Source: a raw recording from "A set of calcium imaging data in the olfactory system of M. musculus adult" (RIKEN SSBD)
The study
In vivo two-photon GCaMP imaging in adult mice of sensory neuron cell bodies, their axon terminals in olfactory bulb glomeruli, and mitral/tufted cell dendrites and cell bodies. The collection was made to compare activity during nasal airflow (natural breathing, artificial sniffing or continuous flow) and during odors at several dilutions.

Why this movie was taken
It is one odor trial of many, in olfactory bulb glomeruli (mitral/tufted cell dendrites, inferred). Odor: benzaldehyde 1:2000 (inferred from the file label). Artificial sniffing, one cycle per 0.6 s (inferred). GCaMP variant not recorded. Both panels show the same 509 x 24 µm strip, 0.66 µm per pixel. Top: gray fluorescence, lightly smoothed. Bottom: dF/F against the mean of 36-41 s, 4 µm blur: black no change, red +30%, yellow +80%, white +150% or more, blue -25%, cyan -50%. 264 frames, 0.106 s apart, each the mean of 3 scans, cover 36.0-63.9 s of a 70 s recording. Stimulus times are not recorded; onset near 43 s is inferred from sampled trials of the series, offset unknown. No breathing trace, motion or bleaching correction; detector offset not subtracted. Glomerular borders are not labelled.

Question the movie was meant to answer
Does calcium fluorescence along the strip change during the benzaldehyde trial, and if so where, when and in which direction, and does it vary with the sniff cycle?

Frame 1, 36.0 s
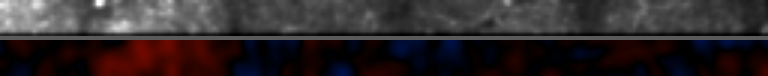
Mitral and tufted cells, the bulb's output neurons, probably supply the GCaMP signal here, through apical dendritic tufts packed into glomeruli. Each glomerulus collects axons from sensory neurons expressing one receptor type. Those axons release glutamate onto the tufts, while periglomerular and short-axon cells shape the response by inhibition, so tuft calcium can rise or fall. In other work, sensory neurons also respond to the mechanical pressure of airflow, so breathing alone can drive the bulb rhythmically [PMC8007577]. The trial asks how benzaldehyde changes activity when it arrives on top of that airflow drive.

The tissue is now in its pre-odor state, but it is not silent. The resting fluorescence shows mottled neuropil interrupted by darker gaps, which may be glomerular borders or vessels. Within bright neuropil, one stretch roughly 80-90 µm long, about the size of a glomerulus, sits about 9% above its own baseline mean (14% at most), while the rest of the strip shows only weak, patchy deviations. Such a compact rise suggests that tufts sharing an input are active together, perhaps driven by the artificial sniff or by a spontaneous burst. A single frame cannot separate these, nor fully exclude slight tissue movement; recurrence every 0.6 s would favor airflow.

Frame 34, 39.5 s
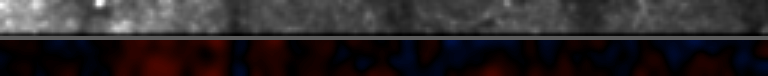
The tufts in the bright glomerulus-sized stretch are being driven rhythmically before the odor is expected, so the airflow itself is probably exciting them. Their calcium rises together to about +5-10% and falls to about -5 to -10% once every 0.6 s, with crests at 36.6, 37.2, 37.8, 38.3, 39.0 and 39.6 s. That regular period matches the artificial sniff and rules out a single burst or a slow decline. Each pulse of airflow probably opens mechanosensitive channels in the sensory neurons feeding this glomerulus, and their glutamate release then lifts tuft calcium, which clears before the next sniff.

The neuropil pattern stays in place, which argues against tissue movement. Airflow drive is selective among glomeruli: the same rhythm is only about a quarter as strong, or less, elsewhere, reaching 1-3% in phase with the bright stretch in a region across the widest dark gap and in the tufts just across the neighboring gap. Those neighboring tufts also rise weakly near 39.0 s, too briefly to call a response. The differences probably reflect how strongly each glomerulus's sensory input responds to pressure.

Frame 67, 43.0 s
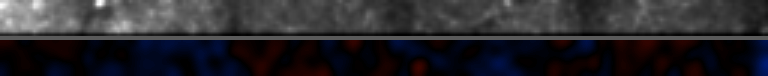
The airflow-driven tufts keep their steady rhythm, with no odor response in them by 43.0 s. Calcium in the bright stretch continues to swing between about +8% and -10% every 0.6 s, and its lows at 39.9, 41.1, 42.3 and 42.9 s are ordinary troughs between sniffs, not inhibition. An unchanged crest, trough and timing mean that sniff delivery and the sensory response to it are stable, a useful reference for judging what benzaldehyde adds.

Other tufts fire brief, weak events that the rhythm does not explain. Beyond the wide dark gap, tufts in one region rise to about +8% at 41.4 s. The tufts beside them rise to +9% at 42.0 s and fade over about half a second. Across the gap, the dim stretch next to the airflow-driven tufts then reaches about +8-10% at 42.7 s. Each event keeps to its own territory, so these are local inputs and not a field-wide shift or movement. They are probably ongoing activity in separate glomeruli, since each has gone or nearly gone by 43.0 s and none is sustained.

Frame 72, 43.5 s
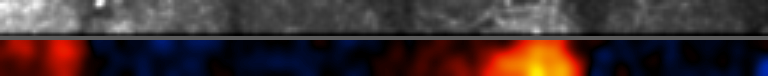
Tufts in two separate places along the strip have begun a strong calcium rise, the first convincing candidate for a benzaldehyde response. In a region about 65 µm long, calcium stays within about 10% of baseline until 43.3 s, then averages about +24% at 43.4 s and +50% at 43.5 s, with the strongest part above +80%. Its dendrite-like processes brighten in place, arguing against movement. Odor-driven glutamate from sensory axons is probably depolarizing these tufts and opening calcium channels. The rise stops at a dark gap on one side but grades weakly into neuropil on the other, so only one border is clear.

The glomerulus-like stretch at the strip's end starts in the same tenth of a second but more weakly, averaging +17% by 43.5 s and about +30% at its strongest. The airflow-driven 80-90 µm stretch beside it is simply completing its usual cycle, from a +7% crest at 43.2 s to a -5% trough at 43.4 s, so it shows no odor response yet. The selectivity and the abrupt, shared start favor odor, but later sniffs must show whether activation persists.

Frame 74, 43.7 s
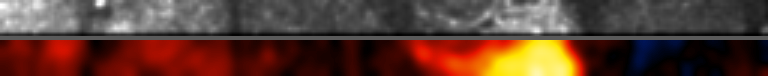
The response of the strongly activated tufts deepens and now takes in the neuropil beside them. Calcium in the 65 µm core climbs from about +50-80% to roughly +80-110%, while the flank that was only weakly positive at 43.5 s reaches about +30-50% along its curved, dendrite-like processes. The active territory now spans about 115 µm between two dark gaps, so the missing border has appeared. This could be one glomerulus whose tufts fill unevenly, or two neighbors with different sensitivity or latency; the color-map blur is far too small to explain the spread. Continued glutamate input probably outpaces calcium clearance, although slow GCaMP kinetics also contribute.

The end stretch levels off near +15-20%, with its strongest part near +28%, so its rise has already stalled. The airflow-driven stretch turns from slightly below baseline to about +16%, on its usual schedule but nearly twice its pre-odor crest. The airflow rhythm therefore continues, and weak odor drive is probably added to it. The tufts beyond the core's far gap stay near or just below baseline, keeping the response selective.

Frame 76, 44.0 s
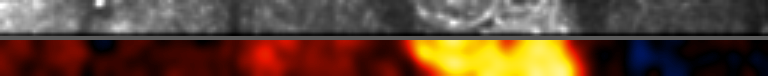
The flank of the activated region is catching up with its core, so benzaldehyde-responsive tufts seem to be recruited with different delays. Flank calcium climbs from about +30-50% to +60-80% by 43.9 s and roughly +80% by 44.0 s, while the core holds near +80-110%. The dark gaps still bound the activity, so the flank fills in rather than spilling outward. A small weaker notch remains between flank and core, and the flank's curved processes outline a rounded area; both lean toward two neighboring glomeruli, though one unevenly innervated glomerulus remains possible. The later rise probably reflects slower or weaker receptor input, perhaps boosted by the next sniff.

Tufts in the dimmer stretch between this region and the fluctuating one now rise from about +5-10% to +15-20%, with a patch near +30%. Meanwhile the fluctuating and end stretches decline to about +5-10% and +15%. These opposite trends point to local drive with different timing, not a strip-wide shift; whether the new rise is odor or airflow is unresolved.

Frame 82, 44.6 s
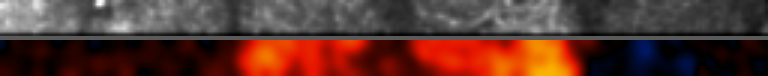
The strongly activated tufts now pass their peak while the dimmer stretch between them and the fluctuating tufts is recruited. The flank, last to rise, falls first, from about +80% at 44.1 s to +35-40% by 44.6 s. The core stays near +80-110% until about 44.3 s, then drops to +55-70%. Separate rise and fall times strengthen the case for two neighboring glomeruli. Calcium clearance probably now outpaces entry, as sensory drive wanes between sniffs or local inhibition builds; these frames cannot tell which.

Tufts in the dimmer stretch dip to about +10-15% at 44.2-44.3 s, then climb to +30-50% across roughly 85 µm. This second, larger rise comes about one sniff after the first, suggesting sniff-paced odor drive that builds up, though two peaks are thin evidence. The fluctuating stretch dips slightly below baseline, peaks near +15-20% at 44.4 s and returns to baseline. Its peaks, again about 0.6 s apart, favor airflow pacing with a different phase. The end stretch also fades to baseline, so its odor response was brief.

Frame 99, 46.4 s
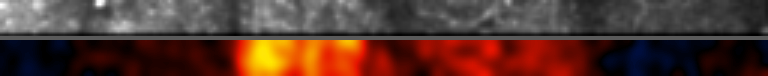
Benzaldehyde responses are now paced by the sniff cycle in several tuft groups, but they evolve in opposite directions and at different sniff phases. Core tufts rebound to about +70% at 44.9 s, so the fall by 44.6 s was largely a between-sniff trough. They peak again at 45.4 and 46.1 s, with troughs at about 45.2, 45.9 and 46.5 s, as peaks shrink to about +40% and calcium by 46.4 s is down to +18%. Flank peaks fall much less, only from +38% to +32%, and come about 0.06 s later, which favors two glomeruli with different inputs. Receptor adaptation, presynaptic inhibition or local inhibition could cause the core's run-down.

The airflow-driven stretch keeps its own timing, cresting about 0.12 s after the core. Its swing is as large as before odor but rides about 8% higher, so odor seems to add steady drive there without deepening the rhythm.

Tufts in the formerly dimmer stretch instead climb from about +30% to +50% on average, with crests at 45.1, 45.8 and 46.4 s, close to the core's troughs. Before odor, core and dim-stretch ripples came in phase with the airflow-driven stretch; benzaldehyde has moved the core earlier in the sniff and the dim stretch later. Such shifts fit odor input arriving with its own latency on top of airflow drive. The end stretch slips only 1-2% below baseline, near flicker.

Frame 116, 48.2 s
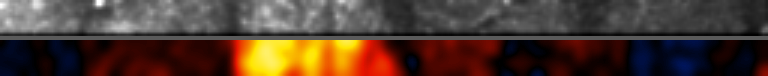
Benzaldehyde activity is shifting between glomeruli: the first strong responders run down while the later-recruited tufts become the dominant group. Core tufts still peak at 46.6, 47.2 and 47.9 s, but peaks shrink from about +32% to +13%, and the trough at 48.2 s reaches baseline. Receptor adaptation or growing presynaptic inhibition could do this; if the odor is still on, its departure cannot be the cause. The flank outlasts the core, reaching about +19% at 47.9 s with a sharp edge between them, which strengthens the two-glomerulus reading.

The formerly dimmer stretch climbs to about +90-100% at its strongest part, cresting at 47.0, 47.6 and 48.1 s, when the core is low. This repeated near-antiphase, a lag of about 0.25 s behind the core, supports sniff pacing with a different delay, over a sustained calcium load. Its tufts nearest the gap rise to about +25-35%.

The airflow-driven stretch keeps its rhythm at full strength, about 0.12 s behind the core and still riding some 8% above its pre-odor mean. Beyond the core's far gap, most neuropil stays at baseline; only narrow patches dip about 5-9%. That is too little to claim suppression of a whole neighboring glomerulus.

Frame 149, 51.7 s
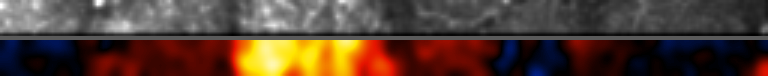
The late-recruited tufts have reached a sustained but still sniff-paced plateau, while the core falls almost silent. Calcium in the dominant stretch creeps from about +90-100% to +110-120% at its strongest part by 49.4 s, then holds there to 51.7 s, with its borders and internal pattern fixed. Each sniff still lifts it by roughly 10% above its troughs, about 0.15 s after the crest in the airflow-driven stretch. Entry and clearance are therefore in balance over each cycle, probably through continuing sensory drive, perhaps with recurrent excitation among tufts. The pacing and plateau suggest odor is still present, so the core's run-down more likely reflects adaptation or inhibition than odor loss.

Core peaks shrink from about +9% at 48.4 s to baseline by 51 s, although a ripple of about 2% persists and still leads the airflow-driven stretch. Only a narrow band beside the flank goes 5-10% below baseline. Flank tufts remain active, with sniff crests falling from +25% at 48.6 s to a steady +15-17%. That persistent split favors two glomeruli. The airflow-driven stretch cycles without a break, its crests easing from +17% to about +11% as the added odor drive weakens.

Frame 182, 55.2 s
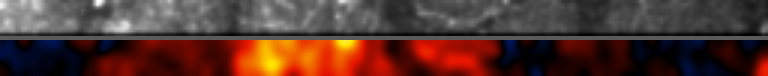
The late-recruited tufts are leaving their plateau while the flank tufts begin to reactivate, and both stay locked to the sniff. In the dominant stretch, sniff-averaged calcium falls from about +72% to +54% across its width, and from about +90% to +66% in its brightest part, mostly by 54 s. Its borders hold and it still rises and falls by about 10% every 0.6 s, so the same tufts receive the same pacing with less effect. The core earlier lost much of its calcium within a few sniffs, so this slower fall suggests gradually waning drive, through adaptation, inhibition or depleted transmitter release, rather than abrupt loss of input.

Flank crests stay at +12-15% until 54.1 s, then grow on successive sniffs to +17% at 54.5 s and +21% at 55.2 s, including along the curved process. This stepwise growth at the sniff rate points to strengthening phasic input or weakening inhibition, not to a random burst. The adjoining core keeps only a faint ripple between about -5% and +1%, again favoring two glomeruli. The airflow-driven stretch continues with crests near +10%.

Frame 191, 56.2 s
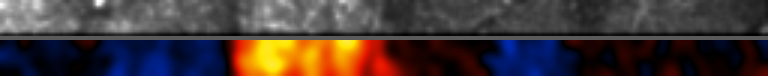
Several tuft groups lose their sniff-paced odor activity together at about 55.5 s, so their odor input has probably just ended. Flank calcium falls from +21% at 55.2 s to +5% by 55.7 s and +2% by 56.2 s, with no crest on the next sniff. Core tufts lose their remaining ripple and sink to about -9%. The dominant tufts stop oscillating too, yet their calcium does not drop: it climbs from a trough near +47% at 55.1 s to about +60% and holds there. The airflow-driven stretch keeps cycling with undiminished swing, though its mean returns almost to the pre-odor level. Sniffing therefore continues while the odor contribution goes.

No offset is recorded, but in a companion airflow trial of this same strip the response lasts from about 43.5 to 56 s. A shared schedule would put odor offset here; a coincident network change is a less likely alternative.

The dominant tufts' persistence without pacing suggests lingering odor, a long sensory afterresponse or recurrent excitation. The core's fall below baseline could come from inhibition or loss of tonic input. In other work, suppressed mitral/tufted calcium was nearly always accompanied by reduced glutamate input [PMC8059884], which favors the latter.

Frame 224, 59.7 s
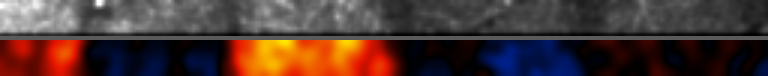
Tufts in the end stretch, quiet since their brief response near odor onset, become strongly active again about 2.5 s after the other groups lost their odor pacing. Their calcium reaches about +4% at 57.4 s, jumps from +6% to +18% between 57.9 and 58.2 s, and averages near +30% at its crests by 58.7 s, with +40-50% at its strongest point. The same neuropil brightens in place, up to its dark gap. The activity is paced by the sniff from the start, with crests at 58.7 and 59.3 s and troughs near +20%, so breathing gates it, probably through sensory input.

At nearly the same moment the dominant tufts step down, from about +67% at 57.4 s to +45% by 58.0 s, before partly recovering. The airflow-driven neighbor continues its cycle and its crests swell from about +7% to +15% at 58.8 s, then shrink. Lowered odor concentration at the epithelium, release from inhibition, or an odor-off response could link these changes; some mitral/tufted cells do respond to falling concentration in other work [PMC6397952]. A spontaneous event remains possible. Release is not strip-wide, because core tufts stay at about -8% and the flank near baseline.

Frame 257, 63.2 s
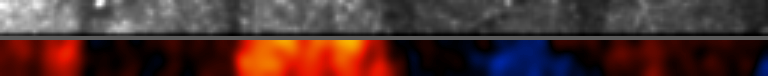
The odor-linked activity is fading slowly, not switching off. Calcium in the dominant late-recruited tufts slips from about +50% on average at 60.1 s to +40% by 62 s and then holds, with the strongest parts still above +50%, about 20 s after the inferred onset. Its small ups and downs no longer follow the sniff consistently. The end stretch eases too, its crests falling from about +34% at 60.5 s to +25% at 62.9 s, but it keeps rising and falling with every sniff, slightly ahead of the airflow-driven stretch. Both keep their borders. In other work, glutamate input to some glomeruli declines slowly after odor offset [PMC8059884], so prolonged sensory input can explain such tails, as can recurrent excitation. The end stretch's repeated, sniff-paced crests make a brief spontaneous burst unlikely.

The airflow-driven tufts cycle between about -8% and +10% every 0.6 s, much as they did before odor, so airflow pacing is intact.

Core tufts stay near -8%, while neuropil beyond their far gap rises weakly to about +5%, touching +9% at 63.1 s, with a faint sniff rhythm of its own. That contrast, with the flank at baseline, argues against strip-wide bleaching and favors locally reduced drive or inhibition in the core.

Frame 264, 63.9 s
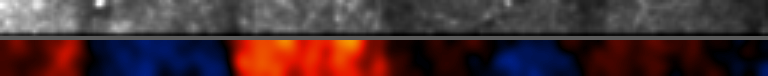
The sniff-driven input is still running as the recording ends, while the odor-linked activity persists beside it. Tufts in the airflow-driven stretch complete another full cycle here: calcium sinks to about -6% at 63.4 s, jumps to about +7% at 63.6 s, then falls back to about -7% by 63.9 s. Their swing and timing are nearly unchanged since before odor, so the airflow drive itself has not weakened.

The end stretch shares the sniff drive, rising from +13% to +20% and back to +12%. The dominant tufts hold near +35-40% on average, with almost no modulation at this phase. Since calcium clears within a fraction of a sniff in neighboring tufts, a response lasting some 20 s probably needs continuing calcium entry, from lingering odor or recurrent excitation, and not just slow GCaMP decay.

Core tufts stay near -7%, and the small airflow ripple they showed before odor has gone although airflow continues. These tufts therefore seem to have lost a tonic, airflow-linked input that was part of their baseline, through adapted sensory neurons or presynaptic inhibition; direct inhibition of the tufts is also possible. Without a recorded offset, odor-off effects cannot be proved.

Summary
Sensory axons release glutamate onto mitral/tufted dendritic tufts (cell identity inferred) in glomeruli, where local inhibition shapes the calcium response. Before odor, one 80-90 µm stretch already rose and fell by about 8% every 0.6 s, fitting airflow drive, and it kept that rhythm throughout. From 43.4 s, a 65 µm core and then its flank rose to about +80-95% by 44.0 s; the end stretch rose briefly to about +18%. Core calcium then oscillated with shrinking peaks, reached baseline between sniffs by 48.2 s and settled at -7 to -9% from about 56 s. Tufts in a formerly dim 85 µm stretch were recruited sniff by sniff from 43.7 s, about 0.25 s behind the core. They held a sniff-paced plateau near +70-80% (+110-120% at their strongest) from 49.4 to 51.7 s, then declined unevenly to about +35-40%. At about 55.5 s, core, flank and late-recruited tufts all lost their sniff pacing, probably because odor ended. The end stretch reactivated, sniff-paced, from about 58 s. Activity thus passed between tuft groups while sniff drive continued, probably through differing receptor input, adaptation and inhibition.

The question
Yes: calcium changes during the trial, differently by place. It rises in the core and flank (43.7 s), then in the late-recruited stretch (46.4 s, still high at 56.2 and 63.9 s), and late in the end stretch (58.7 s). It falls slightly below baseline in the core (56.2 and 63.9 s). Sniff-cycle variation is clear: in the airflow-driven stretch from start to end, in core, flank and late-recruited tufts until about 55.4 s, and in the end stretch after 58 s. Odor changes its phase: relative to the airflow-driven stretch, core crests come about 0.12 s early and late-recruited crests 0.14-0.18 s late. The movie answers where, when and direction clearly, but cause only partly: odor times and breathing are unrecorded and there is no odor-free trial at unchanged airflow. A companion trial of the same strip, with increased airflow and no odor named, responds from about 43.5 to 56 s, supporting a stimulus of that length here. Drift is negligible, and stable neighbors argue against bleaching.

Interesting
1. Benzaldehyde split the sniff timing of tuft groups that had rippled together before odor: core earlier, late-recruited later, nearly antiphase until about 55.4 s. With increased airflow instead, the same two groups stayed close to the airflow-driven stretch's phase. This could encode odor by sniff phase, through input latency or inhibition. Fairly sure of the shift, seen over about 18 cycles in one trial; unsure of the cause. Test with a recorded sniff trace, varied sniff rates and imaging of sensory terminals.

2. Core tufts ran down as the late-recruited tufts took over, then fell below baseline and lost their small airflow ripple after about 55.5 s. Receptor adaptation or presynaptic inhibition removing airflow-linked input would explain both; lateral inhibition is possible, though other work found suppressed mitral/tufted calcium nearly always matched reduced glutamate input [PMC8059884]. The sequence is clear, the mechanism uncertain. Test by imaging terminals and tufts together, blocking GABA receptors, and running odor-free trials.

3. The end stretch reactivated about 15 s after its first response and some 2.5 s after the other groups lost odor pacing, just as the late-recruited tufts stepped down. This could be an odor-off response, a response to falling concentration, or rebound; sniff pacing makes a random burst unlikely. The rise is convincing, its link to odor offset moderate. Test by varying odor duration across repeats: an off response should follow the offset.

